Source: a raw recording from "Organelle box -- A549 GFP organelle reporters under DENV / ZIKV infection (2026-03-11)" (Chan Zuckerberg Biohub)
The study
Live A549 human lung adenocarcinoma cells, each well carrying one GFP-tagged organelle marker, were imaged every 6 hours as uninfected controls (two wells) or after adding Dengue or Zika virus. The collection allows organelles and cell shape to be compared between conditions.

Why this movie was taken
It is one of 9 fields of the Zika well (D3) with this marker, not chosen for what it shows; fields of one well may overlap and are not independent replicates. Left: GFP-tagged PNPLA2, a marker for lipid droplets, as a maximum projection that may not span the cells' whole depth, shown with gamma 0.7 and fixed contrast; the brightest parts can saturate. Right: the same field in label-free phase, reconstructed from brightfield, one plane only. Spinning-disk confocal, 0.353 µm per pixel. Four frames, at 0, 6, 12 and 18 h after the first; filming began a few hours after virus was added, exact delay and dose not given. No channel shows which cells are infected. Cells can move, divide or detach unseen between frames. Bleaching, drift and focus are uncorrected.

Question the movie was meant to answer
In a well given Zika virus, do the PNPLA2-GFP signal and the cells' number, shape and texture change over 18 h, and if so how?

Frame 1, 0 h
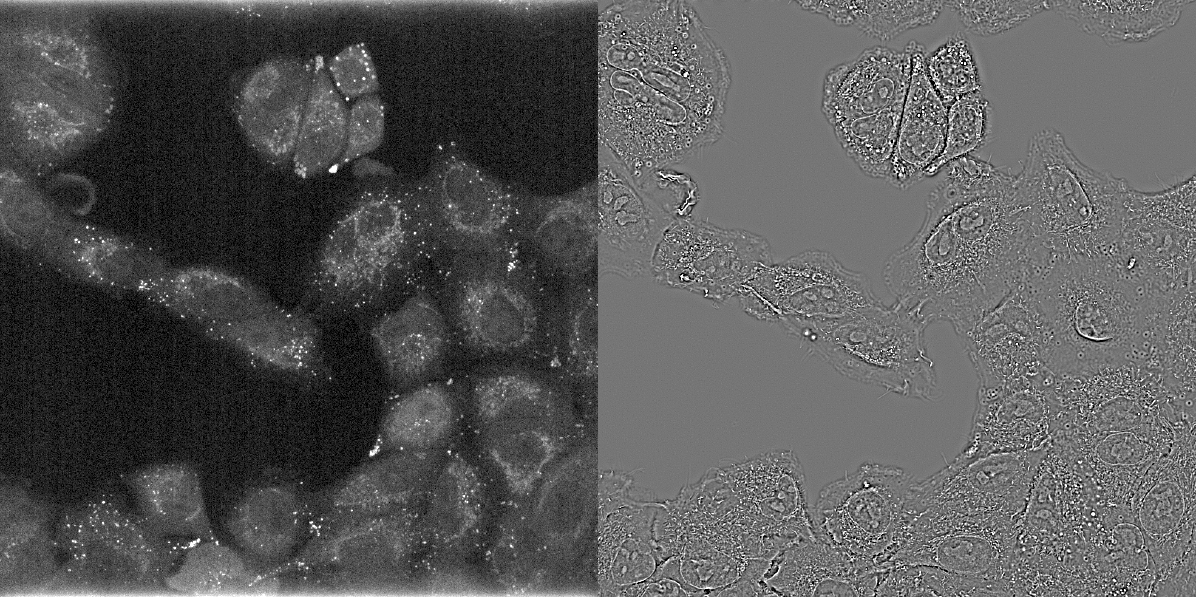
These A549 cells carry GFP-tagged PNPLA2 (ATGL), the lipase that starts triglyceride breakdown at the lipid droplet surface by releasing a fatty acid for energy or membrane synthesis. Droplets bud from the ER, and in other cells PNPLA2 reaches them through the ER [PMC3138737], so its signal can show both compartments. Zika virus copies its RNA in remodelled ER membranes, and flavivirus capsid can bind droplets. The experiment therefore asks whether infection changes this lipid store, its lipase and eventually the cells' survival.

A few hours after virus addition, PNPLA2 lies in scattered puncta, probably droplets, over a weaker cytoplasmic haze. In several cells it also forms a mottled network around the nucleus and a nuclear rim, which suggests an ER pool. Levels and puncta number differ widely between neighbours, and the largest bright clumps, some at cell edges, could be droplet clusters, lysosomes or debris.

Phase shows mostly flat, attached cells with thin margins, clear nuclei and nucleoli and granular cytoplasm, growing as islands around open substrate; one group is more compact, and one broad cell has two nuclei. A wrinkled crescent beside one island encloses a thin, featureless sheet and carries only faint PNPLA2, so it is most likely the ruffled, folded margin of a thin cell, a form also seen in uninfected wells. Widespread cell damage is absent. Early infection could look just like this, so this is a starting point rather than an uninfected baseline.

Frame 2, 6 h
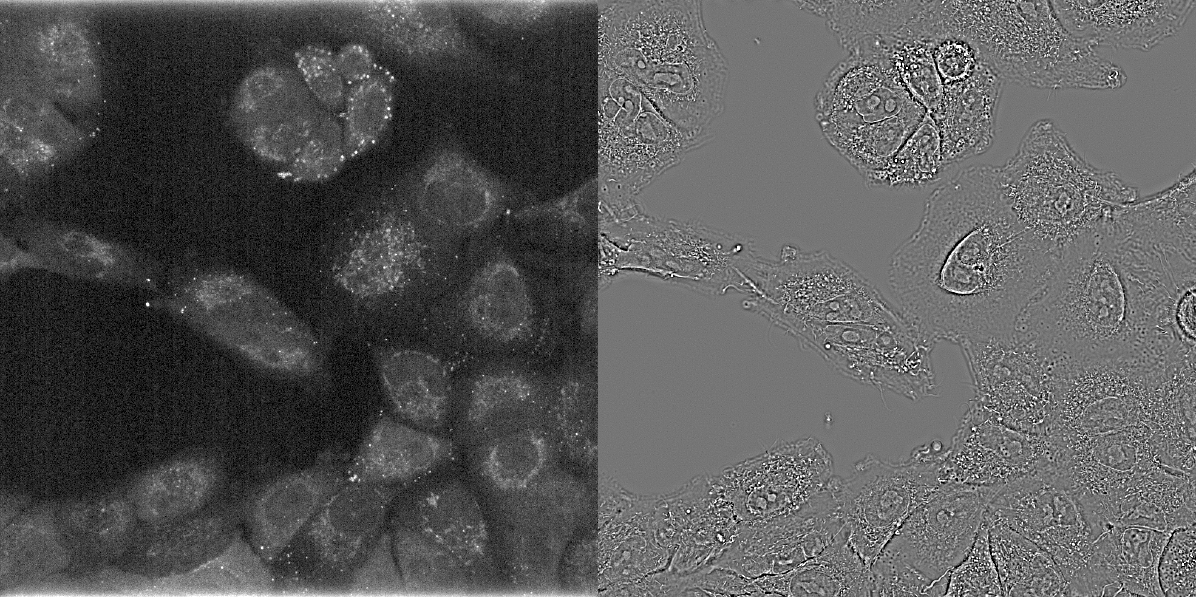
PNPLA2 has shifted from bright scattered droplets toward the weaker, ER-like pool. Across the main island and the elongated pair, bright peripheral puncta are fewer, while perinuclear networks and nuclear rims remain; over the field, countable puncta fall by a third to a half, depending on how bright a spot must be to count. Cells may be consuming small droplets by lipolysis or lipophagy, which Zika stimulates in hepatoma cells [PMC9667116], or the lipase may be leaving droplets that persist. The haze drops less than the puncta, and three uninfected fields show no comparable fall over the same interval, so bleaching alone is a poor explanation. Focus could still contribute, and lipid loss itself is not established.

The response is uneven. The compact group keeps puncta along its outer edge. The broad two-nucleus cell has lost most of the puncta scattered through its outer cytoplasm but keeps the granular PNPLA2 network it already had near its nuclei, now reaching over them. In phase a strong dark edge wraps both nuclei within a wide, smooth margin, so the cell centre probably stands taller over a flatter skirt.

Most cells remain attached and well spread, with no obvious collapse in number. A rounded, refractile cell within the compact group still carries PNPLA2 haze and rim droplets, so it may be rounding for division or simply weakly attached; another at the field's margin could be dividing or dying. The earlier wrinkled crescent is no longer there, so that margin has probably flattened or moved on. None of this identifies infection.

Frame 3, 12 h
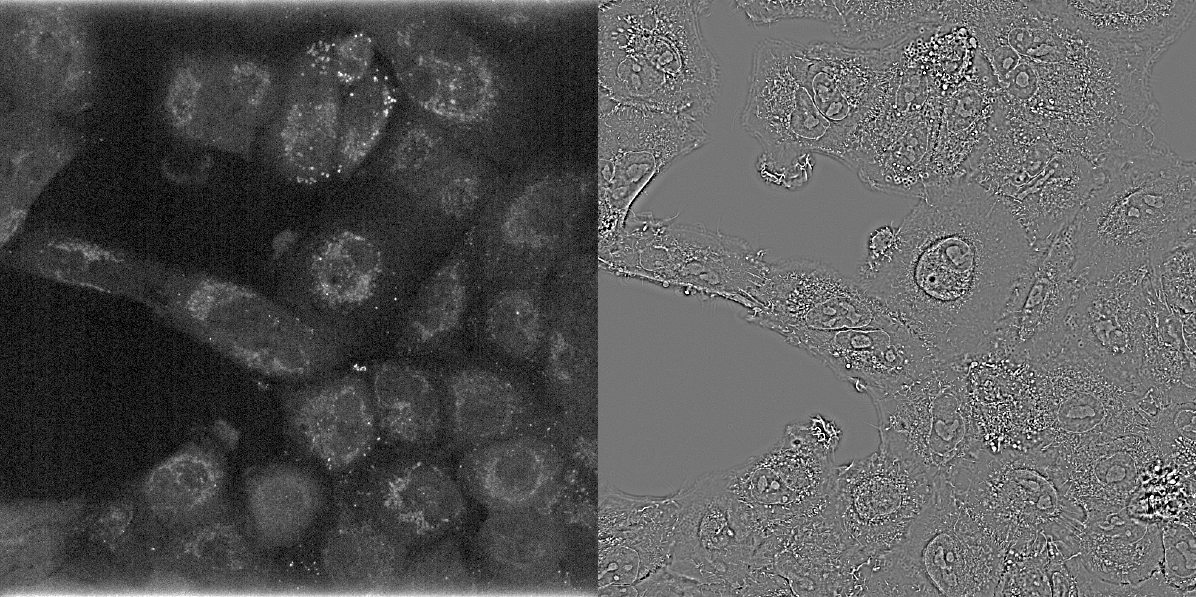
The early loss of PNPLA2 puncta has levelled off, and a few cells now rearrange what remains around the nucleus. In the broad cell the granular network has opened into a ring of coarse signal about the raised centre that holds its nuclei, with similar total brightness, so the pool has moved or been uncovered rather than grown. A cell lower in the island carries thick PNPLA2 clumps along one side of its nucleus; it is probably the cell that already held a smaller clump at 6 h. Zika is known to gather ER into perinuclear replication sites, which in other cells increase from about 16 h after infection [PMC10754076], so the timing is possible, but cell reshaping could do the same.

The compact group has loosened and spread to join its neighbours while keeping bright puncta. Its coarsest clusters in phase coincide with PNPLA2 puncta, and a small intact cell with PNPLA2 haze sits beside them, where the rounded cell was at 6 h. This is a droplet-rich, living corner, with no sign here of a dying cell.

Another island cell has become coarsely granular in phase, yet PNPLA2 still outlines its nucleus and its granules carry no extra lipase, so they may be vacuoles, lysosomes or lipase-poor droplets. Wrinkled, spiky bodies at several free edges carry only faint PNPLA2 and look like ruffled cell margins, which uninfected cells also make. One raised, coarse body near the field's edge could be a dying cell. Cells meanwhile cover more of the substrate, about 83% against 73% at 6 h, so damage has not become general.

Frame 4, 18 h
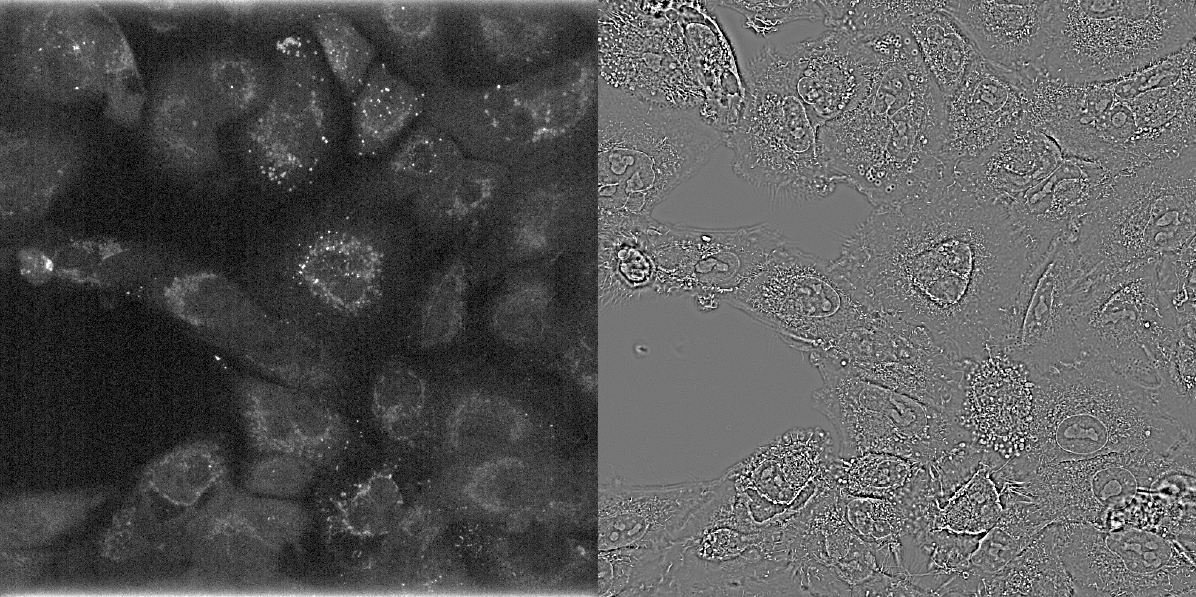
PNPLA2 is returning to discrete puncta in some cells while it fades in others, so its redistribution is not a one-way drain. In the broad cell, the ring around its nuclei now carries about twice as many bright spots as at 12 h, probably lipase loading onto droplets that are forming or gathering there. Cells of the loosened compact group also hold scattered or clustered puncta, and the clusters coincide with refractile granules in phase, which supports their being droplets. Several neighbours keep only a faint haze or thin rim, and the field's total count is nearly unchanged, so this is a shift in a few cells rather than a general recovery. Puncta brightening argues against bleaching alone, though focus may contribute.

In phase, several lower-island cells have acquired angular, dark-edged outlines around the nucleus, and one of them has PNPLA2 clumps along that contour. The broad cell's outline, present since 6 h, is now less rounded. This fits perinuclear membrane crowding, contraction or a taller cell centre, which Zika could cause but is not shown to. A bright, rounded body with internal vacuole-like spaces and dense PNPLA2 patches now sits on the elongated cell and is perhaps dying; the raised coarse body near the field's edge persists.

The coarsely granular island cell is still attached, with a dim PNPLA2 ring and granules that remain lipase-poor. Most cells remain attached and now cover nearly 90% of the field, so spreading and growth still outweigh any loss.

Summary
PNPLA2 (ATGL) starts triglyceride breakdown at the droplet surface, and in other cells it reaches droplets through the ER [PMC3138737], so its position hints at how a cell is handling stored fat. At 0 h, these A549 cells hold it in scattered puncta, over haze and perinuclear networks. By 6 h countable puncta have fallen by a third to a half, mostly in the main island and elongated pair, while the ER-like pool remains; lipolysis, lipophagy or release of the lipase could explain this. The field's count then stays nearly level. The broad two-nucleus cell's granular PNPLA2 network opens into a perinuclear ring at 12 h and a ring studded with bright spots at 18 h, suggesting renewed droplet loading. Other cells fade, and part of the compact group keeps its puncta to the end. Meanwhile that group loosens and spreads, and cell cover rises from about 69% to 89% of the field. A raised coarse body from 12 h, a rounded body at 18 h and angular perinuclear contours suggest local stress or death, without general collapse.

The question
The movie answers partly. PNPLA2 signal changes: puncta decline from 0 to 6 h, mainly at the periphery, perinuclear signal becomes prominent in some cells at 12 h, and puncta brighten in a few at 18 h. The early decline also appears in two other fields of this well, one overlapping this one, and is not matched in three uninfected fields. That makes a difference between wells likely, but it rests on one Zika well with unequal starting levels and unmeasured focus. Cells spread and become more varied in texture, most clearly at 12 and 18 h; uninfected cells spread too, and also show ruffled margins and coarsely granular cells, so these are not signs of Zika. Dark contours wrap the broad cell's nuclei from 6 h and reach several lower-island cells at 18 h; nothing as striking appeared in the two uninfected fields examined closely at 18 h. Number shows no obvious fall, but entry, division and detachment between frames prevent a reliable count. In other A549 cultures, Zika's effect on cell shape begins to register around 24 h after infection [PMC9431523], so limited damage here is no surprise. Without an infection marker, none of this can be assigned to Zika in a given cell.

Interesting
1. The broad cell's PNPLA2 opens from a network into a ring and then a punctate ring. Droplets may be forming or gathering beside perinuclear ER. The rearrangement is clear; its cause is uncertain. Co-image a neutral-lipid dye, an ER marker and viral NS3 or double-stranded RNA, with short intervals in infected and control wells.

2. A coarsely granular island cell persists from 12 to 18 h with only dim PNPLA2, and its granules carry no extra lipase, whereas granule clusters in the compact group do. It may contain lipase-poor droplets or vacuoles, which Zika induces in some cells [PMC7697661]. I am fairly sure of the mismatch, not of the granules' identity. Neutral-lipid and lysosome dyes, a viability dye and electron microscopy could separate these.

3. The early loss of puncta fits Zika-induced lipophagy in hepatoma cells [PMC9667116], yet Zika makes droplets accumulate in neural cells [PMC9992922], and here compact-group cells keep theirs while many spread cells do not. Packing could influence lipid use, or taller cells may simply project more signal. Confidence is low. Measure droplet volume with a neutral-lipid dye in full z-stacks, in replicate infected and uninfected wells at controlled density.

